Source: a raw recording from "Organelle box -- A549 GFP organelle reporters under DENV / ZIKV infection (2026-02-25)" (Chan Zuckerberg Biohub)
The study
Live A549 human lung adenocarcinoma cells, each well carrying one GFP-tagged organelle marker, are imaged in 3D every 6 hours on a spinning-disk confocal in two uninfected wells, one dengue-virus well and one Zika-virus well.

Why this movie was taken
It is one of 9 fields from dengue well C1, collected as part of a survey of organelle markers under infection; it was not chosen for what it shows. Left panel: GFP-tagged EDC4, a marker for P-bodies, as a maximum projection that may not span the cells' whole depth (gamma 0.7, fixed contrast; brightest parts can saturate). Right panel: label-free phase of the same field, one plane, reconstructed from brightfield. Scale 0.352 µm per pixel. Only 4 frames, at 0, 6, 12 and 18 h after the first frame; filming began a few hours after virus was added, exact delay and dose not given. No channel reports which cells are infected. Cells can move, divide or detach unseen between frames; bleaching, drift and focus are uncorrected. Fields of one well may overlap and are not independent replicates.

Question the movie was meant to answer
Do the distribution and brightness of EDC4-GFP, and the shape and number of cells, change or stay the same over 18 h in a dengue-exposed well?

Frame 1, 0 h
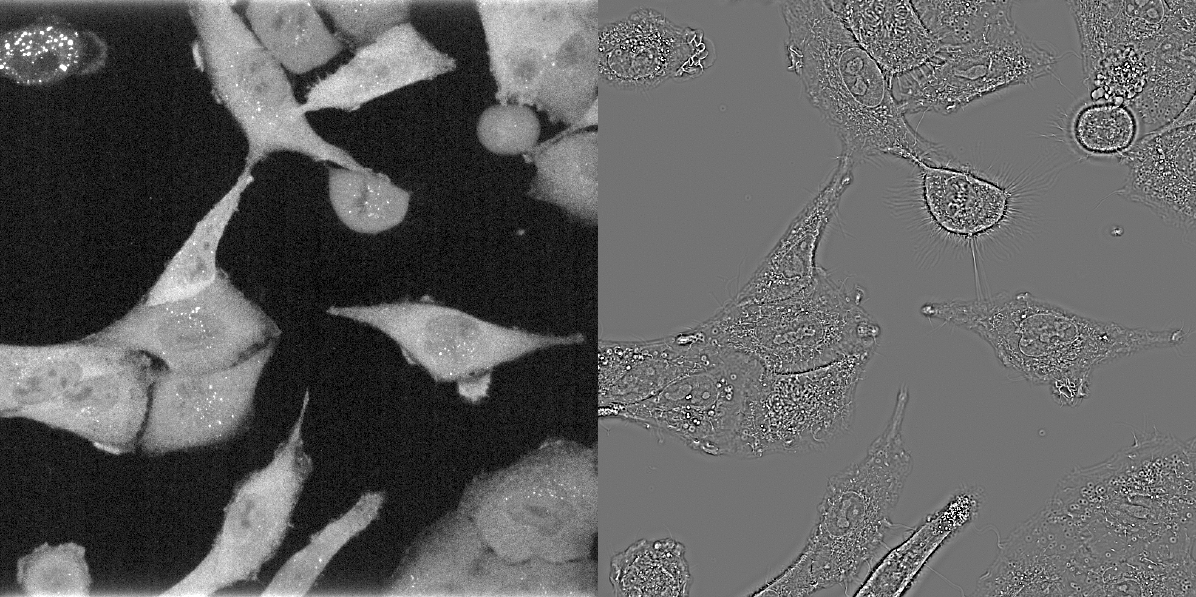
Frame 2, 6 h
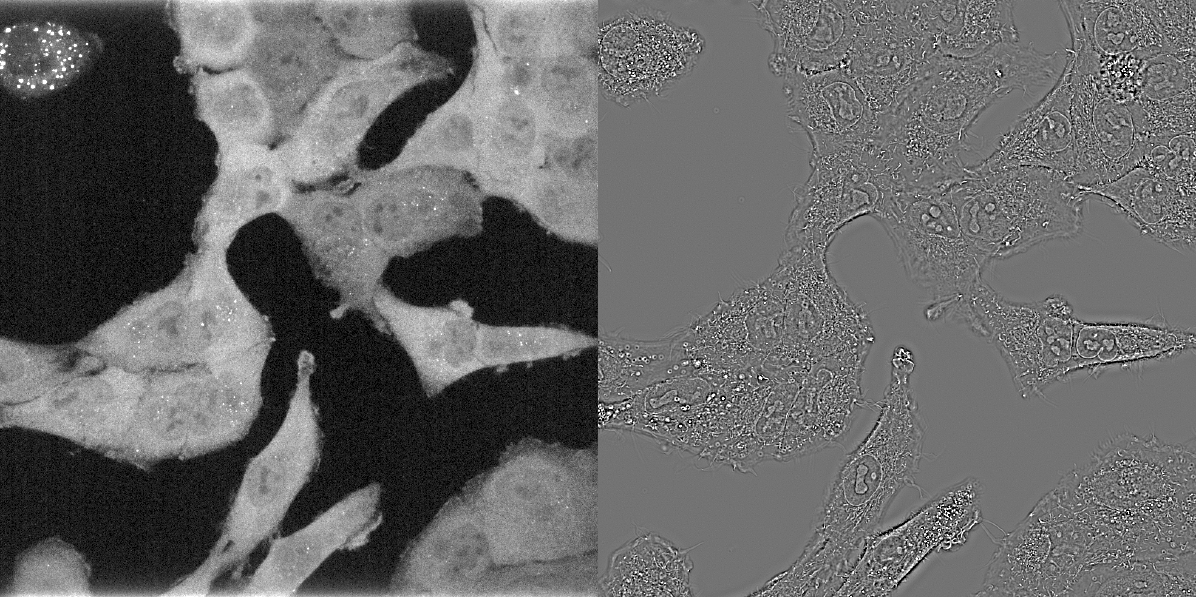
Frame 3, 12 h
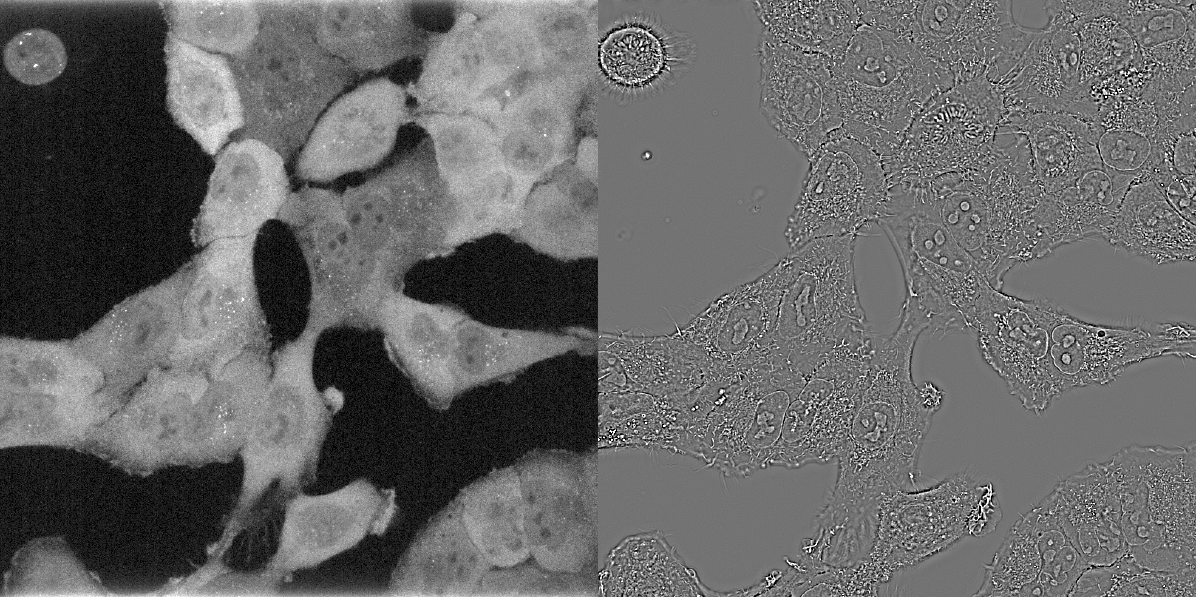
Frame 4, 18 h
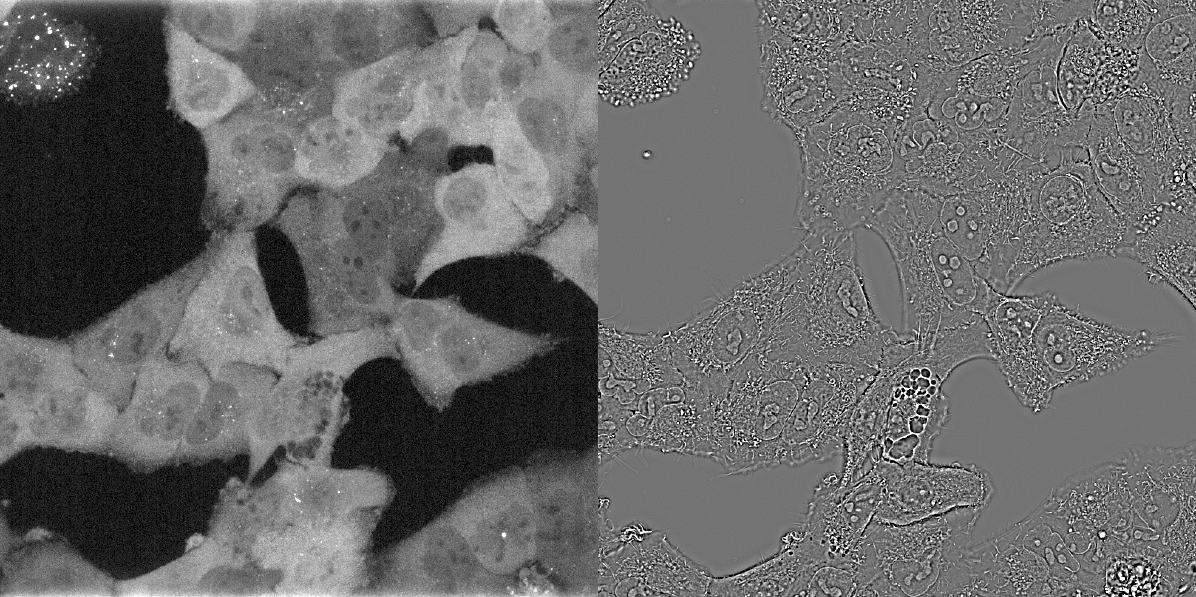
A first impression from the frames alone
Large EDC4 foci mostly dissolve in a mitotic-looking cell, then return in two probable daughters. Frames: this cell has 50 or more bright foci over a depleted cytosol at 0 and 6 h. At 12 h it is a sphere with chromosome-like rods, a brighter diffuse pool and about ten foci. At 18 h two abutting bodies hold many foci again. Established knowledge: P-bodies usually disassemble in mitosis. Inference: mitosis releases most of the condensed pool, and a lasting cell state (high scaffold level, chronic stress or a tag artefact) restores it in both daughters. The roughly ten remaining foci may be a mitosis-resistant subclass. In other work P-body number was not remembered between mother and daughters (PMC3534667), so two-sided return would be unusual. Only one cell shows this, it is cut by the edge, and its infection status is unknown.

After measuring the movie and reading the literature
Bright EDC4 spots mostly vanish in a rounded cell
In one cell of one movie, about 60 bright spots of an RNA-processing protein fell to about four when a cell in its place was round and probably dividing, and six hours later two touching bodies there together held about 60 again, which fits the known behaviour of P-bodies but was seen only once.

The tests that would settle this could not be run: there is no DNA marker, no second P-body protein and no way to follow a lineage through 6 h gaps. The one general test available did not support it. Three other mitotic-looking spheres have 1, 1 and 5 foci, but ordinary interphase areas of equal size are often as poor, and a further rounded cell has 17, more than nearly all such areas. What follows rests on one cell.

P-bodies are condensates of RNA-decay proteins, among them EDC4. At one corner, strong foci number 57 at 0 h, 65 at 6 h, 4 at 12 h and 61 over two touching bodies at 18 h, while noise peaks of the same size number 0-3. At the lowest threshold the 12 h count is 15, so weak foci may persist. The 12 h cell is a sphere with retraction fibres and rod-like texture, which I read as mitosis.

Could the projection have made this? It may not span the whole cell. The sphere's GFP disc matches its phase outline, and if half the cell were imaged so large a loss would be very unlikely, provided foci are scattered independently. Clustering out of range remains possible. Saturation falls mainly in interphase frames and understates the change. No dip occurs elsewhere in the field at 12 h. The diffuse signal doubles, but a rounded cell is thicker, so release into the cytosol is inferred. Phase texture at 6 h shows some association with foci, so a link to granules is not excluded, though loss and return argue against inert ones.

The interphase state is uncommon: no other sampled disc in the main movie holds more than 10 strong foci, against 38-44 here, though a Zika-well group reaches 47 in a different, net-like form. The reader's high scaffold level is weakly disfavoured by the sphere's lower diffuse level, 269 against 376-474 in three other spheres. Cause is untested.

Return in both daughters is the weakest claim. One body holds 50 foci; the other, edge-cut, holds 11, or 7-14 as the hand-drawn border is shifted. Matching diffuse levels favour sisters, but the second may be a neighbour.

The core event is published: in U2OS cells P-bodies vanish around nuclear envelope breakdown and re-form after division, and Hedls (EDC4) disperses too (PMC3534667). That study found no number memory between mother and daughters; one case cannot overturn it. The record reports nothing of this. I judge it known biology in an unusual cell, with no link to dengue shown.

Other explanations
1) Projection depth: part of the rounded cell lies outside the projected stack. Against: GFP disc as wide as the phase sphere with a sharp edge; with half the cell imaged, 6 or fewer of 57 foci has P of about 3e-10, and with a quarter 0.006. That assumes foci are placed independently, so clustering at one pole would weaken it; blur deep in a tall cell would also dim foci. About 8%.
2) Granules or fixed tag aggregates. Phase texture at foci beat nearby rings in all three frames, but a displacement null reduces this: p = 0.45, 0.036, 0.062 at 0, 6, 18 h, and mean phase is lower at foci only at 6 h (p = 0.002). So an association at 6 h is not excluded. Against: loss and return. About 7%.
3) Different cells at different times. Gaps of 6 h and an edge-cut cell leave this open: about 12% for the sphere or lower body, about 35% for the upper body (few foci, close to the border).
4) Dying sphere. Against: retraction fibres, smooth outline, later spread bodies with foci. The beaded 18 h margin leaves later ill-health open. About 4%.
5) Dengue as cause: not testable; infection unmarked, one cell.
6) A mitosis-resistant subclass: three bright foci in one sphere; late dissolution or early reassembly would look the same. The other rounded cell with 17 foci is compatible with it or with an early stage.
(Rivals overlap and do not sum to 100%.)

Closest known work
Nearest: PMC3534667 (opened passages; Aizer et al. 2013). GFP-Dcp1a U2OS cells filmed every 6 min: most P-bodies vanish around nuclear envelope breakdown and re-form in daughters. Hedls, which is EDC4 (established synonym), disperses too (data not shown); anti-Hedls counts are 4±2 in G1, 7±3 in S/G2, undetectable in mitosis. Same: dissolution and return, same protein. Different: far fewer bodies per cell, other cell line, no virus; no mother-daughter number correlation and fewer in daughters. Left as new: only that one very focus-rich cell position regains its foci, which one lineage cannot turn into a result.
PMC4356155 (opened passages): GW bodies depend on the cell cycle, most abundant in late S/G2; different marker.
PMC13615683 (opened passages): DYRK1B promotes P-body number; no mitotic lineages in the passages read.
PMC9987799 (abstract only): EDC4 interactions in P-body assembly.

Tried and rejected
Withdrawn: few foci in three other mitotic-looking spheres as support for dissolution. Equal-area interphase discs are often as poor.
Withdrawn as strong evidence: the diffuse rise. Other mitotic-looking spheres against interphase in their own frames: 385 v 460, 376 v 350, 474 v 372; the fourth rounded cell 393 v 451. A twofold rise is larger than these, but the comparison is across different cells.
Total-signal conservation: rejected, because projection and saturation do not preserve mass.
Two main-movie spheres were first measured at wrong centres; replaced by checks. The first sphere segmentation merged with the field and crashed.
Discs with about equally low diffuse level in DENV_8 hold 0-5 strong foci in those printed.
Search for P-body loss in dengue returned nothing relevant.

